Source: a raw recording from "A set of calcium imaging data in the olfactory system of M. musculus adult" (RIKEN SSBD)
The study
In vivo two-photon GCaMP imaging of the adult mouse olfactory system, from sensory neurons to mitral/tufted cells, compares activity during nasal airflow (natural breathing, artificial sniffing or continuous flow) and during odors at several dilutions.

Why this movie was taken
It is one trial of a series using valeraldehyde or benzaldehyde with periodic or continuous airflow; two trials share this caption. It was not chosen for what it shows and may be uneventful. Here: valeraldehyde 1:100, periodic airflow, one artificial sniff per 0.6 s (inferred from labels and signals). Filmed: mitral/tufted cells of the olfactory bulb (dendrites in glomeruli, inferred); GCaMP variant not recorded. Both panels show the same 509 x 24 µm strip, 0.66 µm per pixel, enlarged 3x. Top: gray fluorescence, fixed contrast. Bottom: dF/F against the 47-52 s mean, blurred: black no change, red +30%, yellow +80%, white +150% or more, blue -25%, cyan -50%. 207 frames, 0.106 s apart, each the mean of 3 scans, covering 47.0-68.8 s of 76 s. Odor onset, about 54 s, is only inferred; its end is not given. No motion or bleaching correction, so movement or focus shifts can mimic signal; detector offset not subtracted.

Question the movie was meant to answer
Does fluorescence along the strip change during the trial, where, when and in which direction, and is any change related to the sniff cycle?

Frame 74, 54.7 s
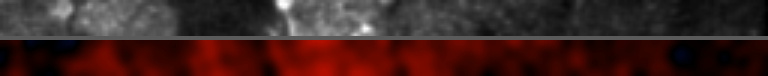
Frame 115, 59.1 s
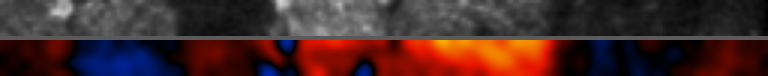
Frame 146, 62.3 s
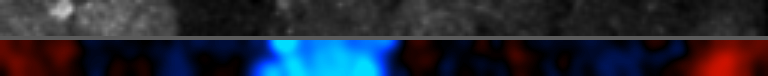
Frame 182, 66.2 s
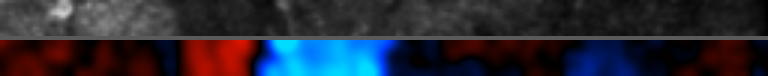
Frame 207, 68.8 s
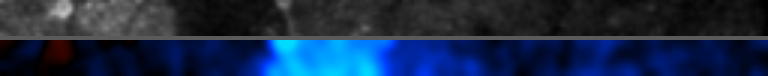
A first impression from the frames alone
The fourth 'glomerulus' may contain two overlapping domains. At odor onset (55.7 s) the far part has already risen while a wedge next to the second glomerulus is still at baseline, with a diagonal boundary. The same diagonal gradient recurs in the trough at 59.1 s. In sampled frames before odor, the near part carries the clearer airflow signal (48.2, 51.6 s). After odor it is the brighter part in raw fluorescence and often differs in sign or strength (63.7, 67.5-68.8 s). Two glomeruli partly stacked in depth, or out-of-focus light from the second glomerulus entering the near part, would both explain this. Slow spread within one glomerulus is a third option.

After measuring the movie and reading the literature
One apparent glomerulus is two functional domains
In one strip of mouse olfactory bulb, a patch that looks like a single unit splits along the same diagonal in 6 of 6 recordings, and in the 3 recordings with pulsed airflow one side follows the airflow about four times more strongly than the other, although both answer odor.

First, what cannot be settled: there is no z-stack and no anatomical marker, so 'two glomeruli' and 'overlapping in depth' are inferences. All six movies show one field, presumably one animal.

A mitral or tufted cell usually sends its main dendrite into one glomerulus, so a patch sharing one input should behave as a unit. The patch called the fourth glomerulus does not. Before odor, its near part follows the artificial sniff about four times more strongly than the far part in 3 of 3 periodic-airflow movies, while both respond to odor similarly in raw fluorescence. The ratio of airflow to odor response forms two groups 4.3-4.5 SD apart; in the neighboring second glomerulus the same measure gives 1.3-2.6. The second principal component draws the same diagonal in 6 of 6 movies (|r| 0.80-0.99), and repeats less well in control patches (medians 0.59-0.64). The reader's refutation test fails even in its broad form: no monotonic scaling links the two parts in any of six movies.

Several measurements narrow the claim. The second component is only 0.9-2.1% of variance, and the far part alone predicts the near part with R2 0.91-0.95. Much of the colored wedge comes from the near part's doubled baseline: raw rises are already equal in frame 84. The delay is under half a frame. The second glomerulus also shows some heterogeneity. The post-odor sign difference is small.

Bleed from the second glomerulus is unlikely: in 2 of 2 valeraldehyde periodic movies the near part keeps 69-85% of its rhythm while that glomerulus keeps 7-8%. Processing could contribute: frames average three scans and are smoothed and displayed at fixed contrast, which blurs the border, and dF/F exaggerates the wedge. It should not create a fixed diagonal with distinct time courses, because the ratio ignores baseline, clipped pixels are at most 0.2%, and halves of each part agree better with each other than the two parts do. Only 21.8 s of 76 s were available.

The simplest explanation is two neighboring glomeruli with an oblique border (inferred, about 65%). The upper border is 11-13 um wide, near an ordinary edge, and the lower one 25-28 um, compatible with a slant or partial overlap. A single divided glomerulus remains possible (about 22%), as no continuous dark seam is visible. Such mixed glomeruli are known in sensory axons, about 4.8% (PMC6265328); what remains new is only the airflow-versus-odor form in mitral/tufted signals. The record does not mention the split and the source paper was not found. In practice, averaging this patch as one region mixes an airflow-following signal with an odor-dominated one.

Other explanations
1. One glomerulus with two compartments (mixed receptor input, or different output-cell tufts), about 22%. For: no seam, shared odors and dominant PC1. Against: two well separated groups; mixed glomeruli are rare, about 4.8% (PMC6265328).
2. Out-of-focus light from G2, about 2%. Against: in 2 of 2 valeraldehyde periodic movies N keeps 69-85% of its rhythm when G2 keeps 7-8%; in the one benzaldehyde periodic movie N is near antiphase to G2 after odor (-165 deg; a single movie with decaying signals).
3. Slow spread within one glomerulus, about 3%. For: N lags F in 6 of 6. Against: lag under half a frame, and the split exists before odor.
4. Pixel-dependent baseline, sensor nonlinearity or display clipping with one shared signal, about 3%. It explains much of the colored wedge, but the monotonic test is against it in 6 of 6 movies; at most 0.2% of window pixels are near saturation.
5. Movement or focus, about 2%. No lateral shift at whole-pixel resolution; focus shifts cannot be tested directly, but a fixed boundary in 6 of 6 movies argues against them.
6. Non-glomerular layer over part of one glomerulus, about 3%. Not testable.

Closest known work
Nearest: PMC6265328 (opened passages): pixelwise PCA of two-photon odor responses shows contiguous functional microdomains inside one anatomical glomerulus, about 4.8% of glomeruli in OMP+/- (and OMP+/+ with GCaMP3), 24.7% in OMP-/-. Same: pixel clusters with contiguous borders in one patch. Differs: sensory axons, large odor panel, two depths imaged, no airflow component. Left as new here: only that the split shows in mitral/tufted signals through airflow versus odor drive, in one field.
PMC6397951 (opened passages): glomerulus-specific onset latencies in juxtaglomerular cells; fits separate glomeruli differing in timing.
PMC6597857 (opened passages): inhalation-linked timing across bulb cell types; no spatial split of one patch in the passages read.
PMC11908152 (opened passages): mitral/tufted glomeruli with mixed response types; no subdomains in the passages read.
PMC5890244 (abstract only): sister mitral/tufted cells of one glomerulus respond differently in time; relevant to the one-glomerulus rival.

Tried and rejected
- Global regression of N on G2, F and a constant: R2 0.91-0.96; F alone nearly as good. Goes against a large difference; the domains differ in a small share of the variance.
- Raw airflow and odor maps correlate weakly (0.06, 0.14, -0.27); the dF/F version (-0.77 to -0.84) is inflated by the shared baseline term.
- PC2 in a narrow near window (137-150) also repeats (median |r| 0.89). That window includes the upper far region because the border is diagonal, so it is not a clean within-domain control; it could also mean N is itself not uniform.
- BIC for two groups is also positive in G2 in 2 of 3 movies, so I rely on separation and on the location of the border.
- My earlier statement that the border is 12-20 um wide throughout was too simple; rows 7-8 are 25-28 um.
- The source paper was searched for and not found.

